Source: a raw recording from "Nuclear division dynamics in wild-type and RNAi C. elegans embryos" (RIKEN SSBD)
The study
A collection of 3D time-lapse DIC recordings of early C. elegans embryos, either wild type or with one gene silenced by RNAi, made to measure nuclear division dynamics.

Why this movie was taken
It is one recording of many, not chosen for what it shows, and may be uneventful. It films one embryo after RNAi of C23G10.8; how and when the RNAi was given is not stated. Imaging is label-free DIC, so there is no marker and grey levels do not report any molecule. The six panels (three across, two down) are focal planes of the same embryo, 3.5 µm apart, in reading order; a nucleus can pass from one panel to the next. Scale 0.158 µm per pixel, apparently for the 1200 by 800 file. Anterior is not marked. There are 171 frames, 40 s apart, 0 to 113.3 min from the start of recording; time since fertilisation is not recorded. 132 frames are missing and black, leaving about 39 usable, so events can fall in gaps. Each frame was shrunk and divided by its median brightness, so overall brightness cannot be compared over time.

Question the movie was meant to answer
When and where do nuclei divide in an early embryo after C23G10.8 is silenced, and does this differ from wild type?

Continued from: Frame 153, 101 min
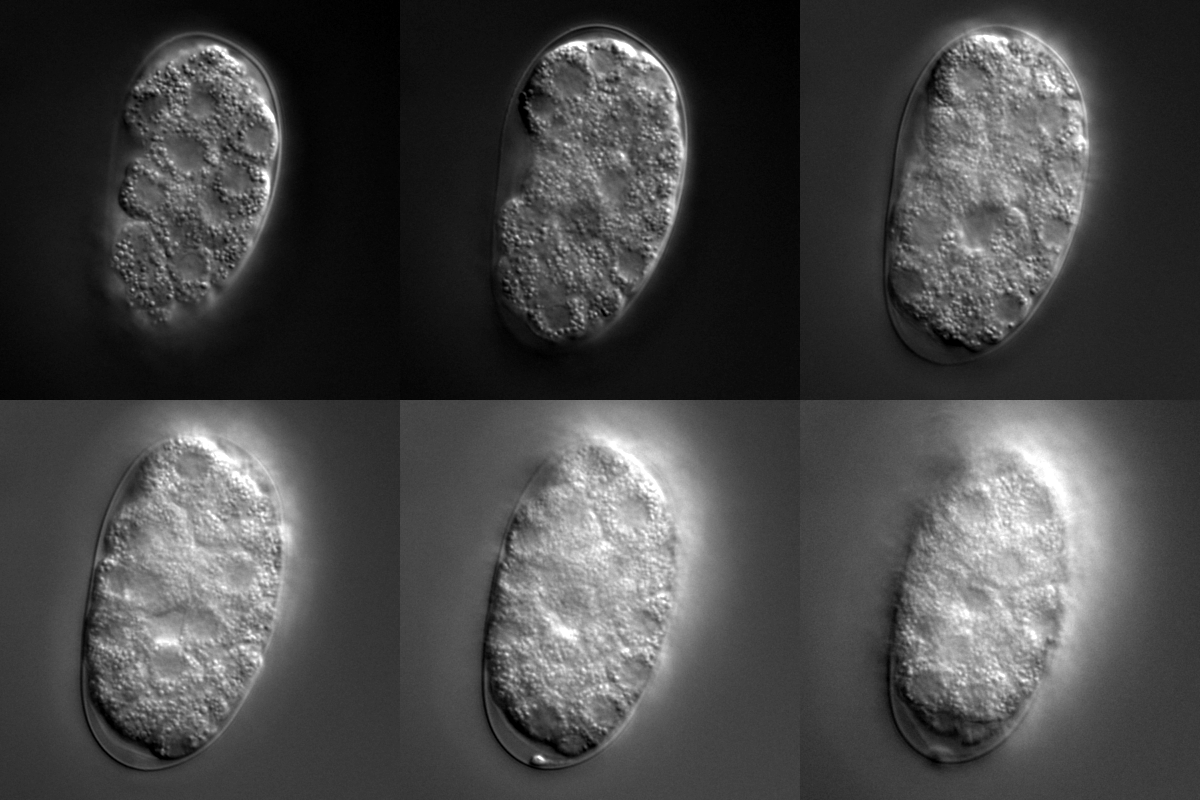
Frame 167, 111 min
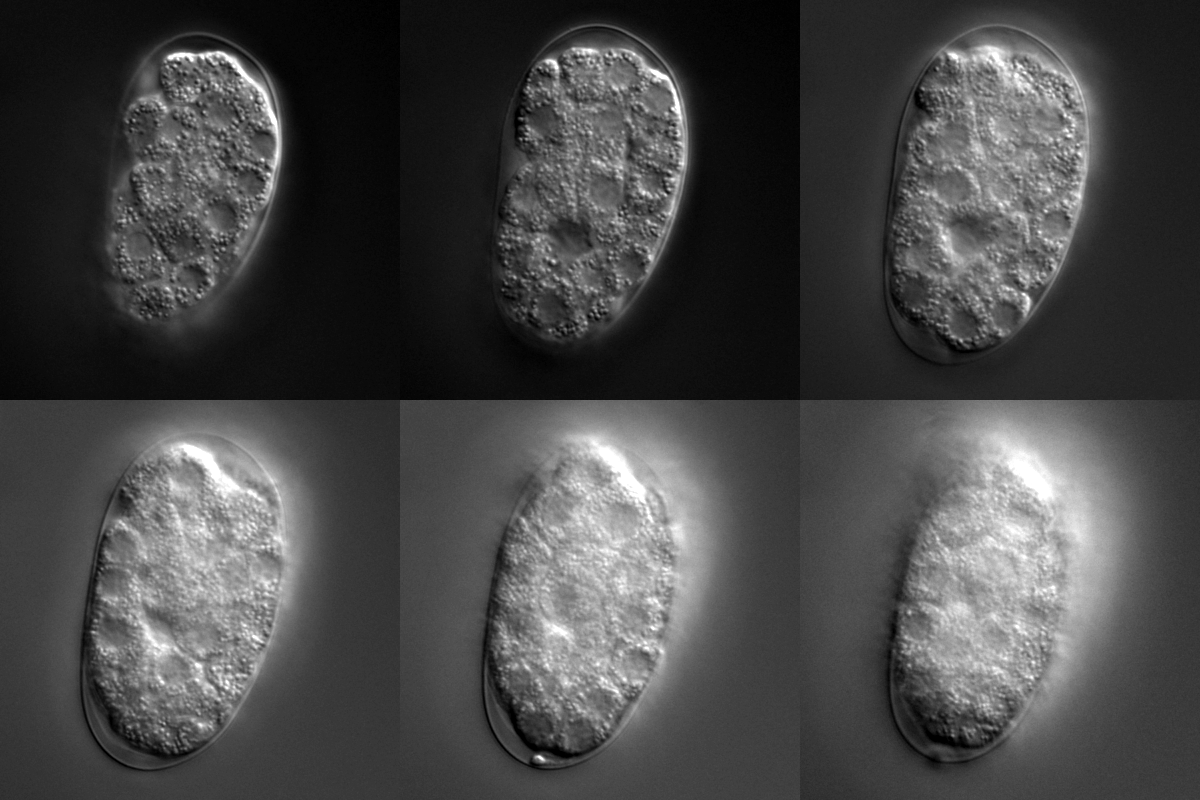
The two endoderm precursors have become four inside the embryo, and the cavity beside them has enlarged. By 107 min four similar nuclei sit in the second and third planes as two side-by-side pairs flanking the positions where Ep and Ea lay at 91 min, each about 4-4.5 µm across against 6-8 µm for the earlier pair, and cells surround them on every flank. They are probably the E granddaughters: in wild type Ea and Ep divide left-right about 19 minutes after the MS daughters (timing, PMC4152275), which would put it near 95 minutes here. Their birth fell in gaps, so lineage is inferred from position.

The angular, granule-free space reached the second plane by 107 min and persists across the second and third planes at 111. Its corners and bright edges fit a fluid-filled blastocoel, and untreated embryos from the same collection show one at this age.

On the shallow side, several large clearings present at 101 min had faded into granular cytoplasm by 107 min, and smaller cells with compact nuclei fill the region by 111. MS descendants, last divided at 73-78 min, are likelier sources than AB cells that divided after 91. A nucleated cell now occupies part of the flank indentation, consistent with neighbours closing over ingressed cells. No RNAi arrest is evident.

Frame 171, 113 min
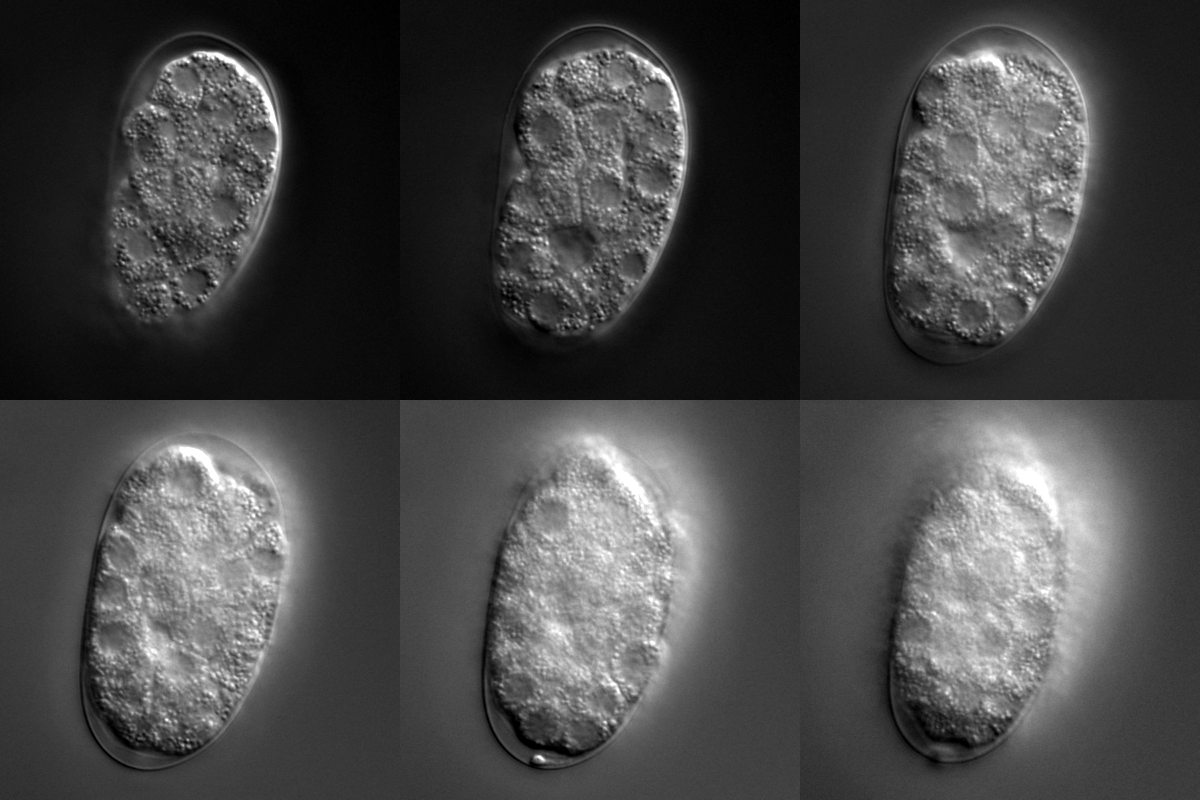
The embryo is largely unchanged over these last two minutes, with most cells in interphase. Nearly all the smooth nuclei in the first three planes, including the two interior pairs that are probably E granddaughters, were already present at 111 min in the same places, so most cells are between divisions rather than newly leaving mitosis. A few nuclei in the half away from the cavity have become sharper, which continued nuclear import or a small shift in depth would explain, and boundaries between neighbouring nucleated cells in the second plane are easier to follow.

The nucleus-like clearings beside the cavity in the fourth plane persist, and no spindle or furrow is visible there. The cavity keeps its size, but its posterior edge is curved beneath a nucleated cell in the third plane, probably one of the interior cells bulging into it. This fits continuing gastrulation.

The recording ends with a compact embryo whose cell cycles are still running and whose presumed endoderm is inside. No gross RNAi arrest appears, but the gaps and unmeasured depletion leave subtle timing defects untested.

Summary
The embryo turns one large cell into many smaller ones by fast cycles that differ by lineage. P0 began with two close pronuclei (0 min) and by 6 min was cleaving unequally into AB and P1, probably through posterior spindle displacement. AB furrowed across the long axis at about 19 min and P1 along it at 21 min. By 29 min all four cells had intact interphase nuclei, with P2 touching EMS and ABp but not ABa, the geometry that supports P2's signalling in wild type.

ABa and ABp divided between 29 and 33 min, EMS at 37, and P2 at about 41. The four AB cells were in mitosis at 46 min and cleaving at 49. MS and E divided by 55-57, C around 62 and P3 probably by 72. AB divided again at 62-72, the MS daughters at 73-78 and C's daughters at 78-85, while Ea and Ep waited. From about 87-91 min the two E nuclei sank roughly one plane; by 107 min four smaller nuclei flanked their former sites inside the embryo, beside a cavity that opened between 91 and 101 min. The recording ends with most cells in interphase.

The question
Partly. To roughly eight cells, time and place are reasonably clear: P0 off-centre (6 min), AB transversely (19), P1 near the long axis (21), ABa and ABp largely along depth (33), EMS near the long axis (36-37), and P2 asymmetrically at the posterior (41). Later rounds can only be bracketed: AB 46-49, 62-72 and probably 91-101; MS and E 55-57; C about 62; MS daughters 73-78; C daughters 78-85; Ea and Ep between 91 and 107 min. Cells overlap and most frames are missing.

Order, asymmetry and pace resemble wild type. From P0's furrow, AB furrowed after about 13 min (12-13.5 in two wild-type recordings of the same collection) and the next AB cells cleaved after about 43 min (41-43 in one of them), so no gross defect appears. The MS-before-E order also matches published lineages (PMC4152275). With one embryo, no stated temperature and unmeasured depletion, the movie cannot exclude subtle delays or show that C23G10.8 is dispensable.

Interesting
1. Two large nuclei in line at the shallow surface persist from E's division (57 min) to 91 min while other cells divide, then lie deeper, and by 107 min four smaller nuclei sit in two side-by-side pairs around the same sites. They are probably Ea and Ep ingressing and dividing left-right. Confidence is moderate, since the division itself fell in a gap. An endoderm reporter such as *end-1* or *end-3*, with membrane and myosin markers and lineage tracing, would test it.

2. A central, granule-free space with angular edges opens by 101 min, reaches shallower planes by 107 and persists to 113. It is probably a blastocoel, and a wild-type recording shows a similar space from about 89 min, so it is unlikely to be an RNAi effect. Confidence is moderate to high. Membrane markers in control and RNAi embryos would show whether its size or timing differs.

3. ABa's daughters are offset in opposite directions at 33 min, before settling side by side by 36. This could be chiral skewing by cortical actomyosin, which in other work turns ABa and ABp by about 20 degrees during cytokinesis (PMC7394549). Confidence is moderate for the offset but low for handedness. Imaging tubulin and cortical myosin, with the view's orientation known, would test it.

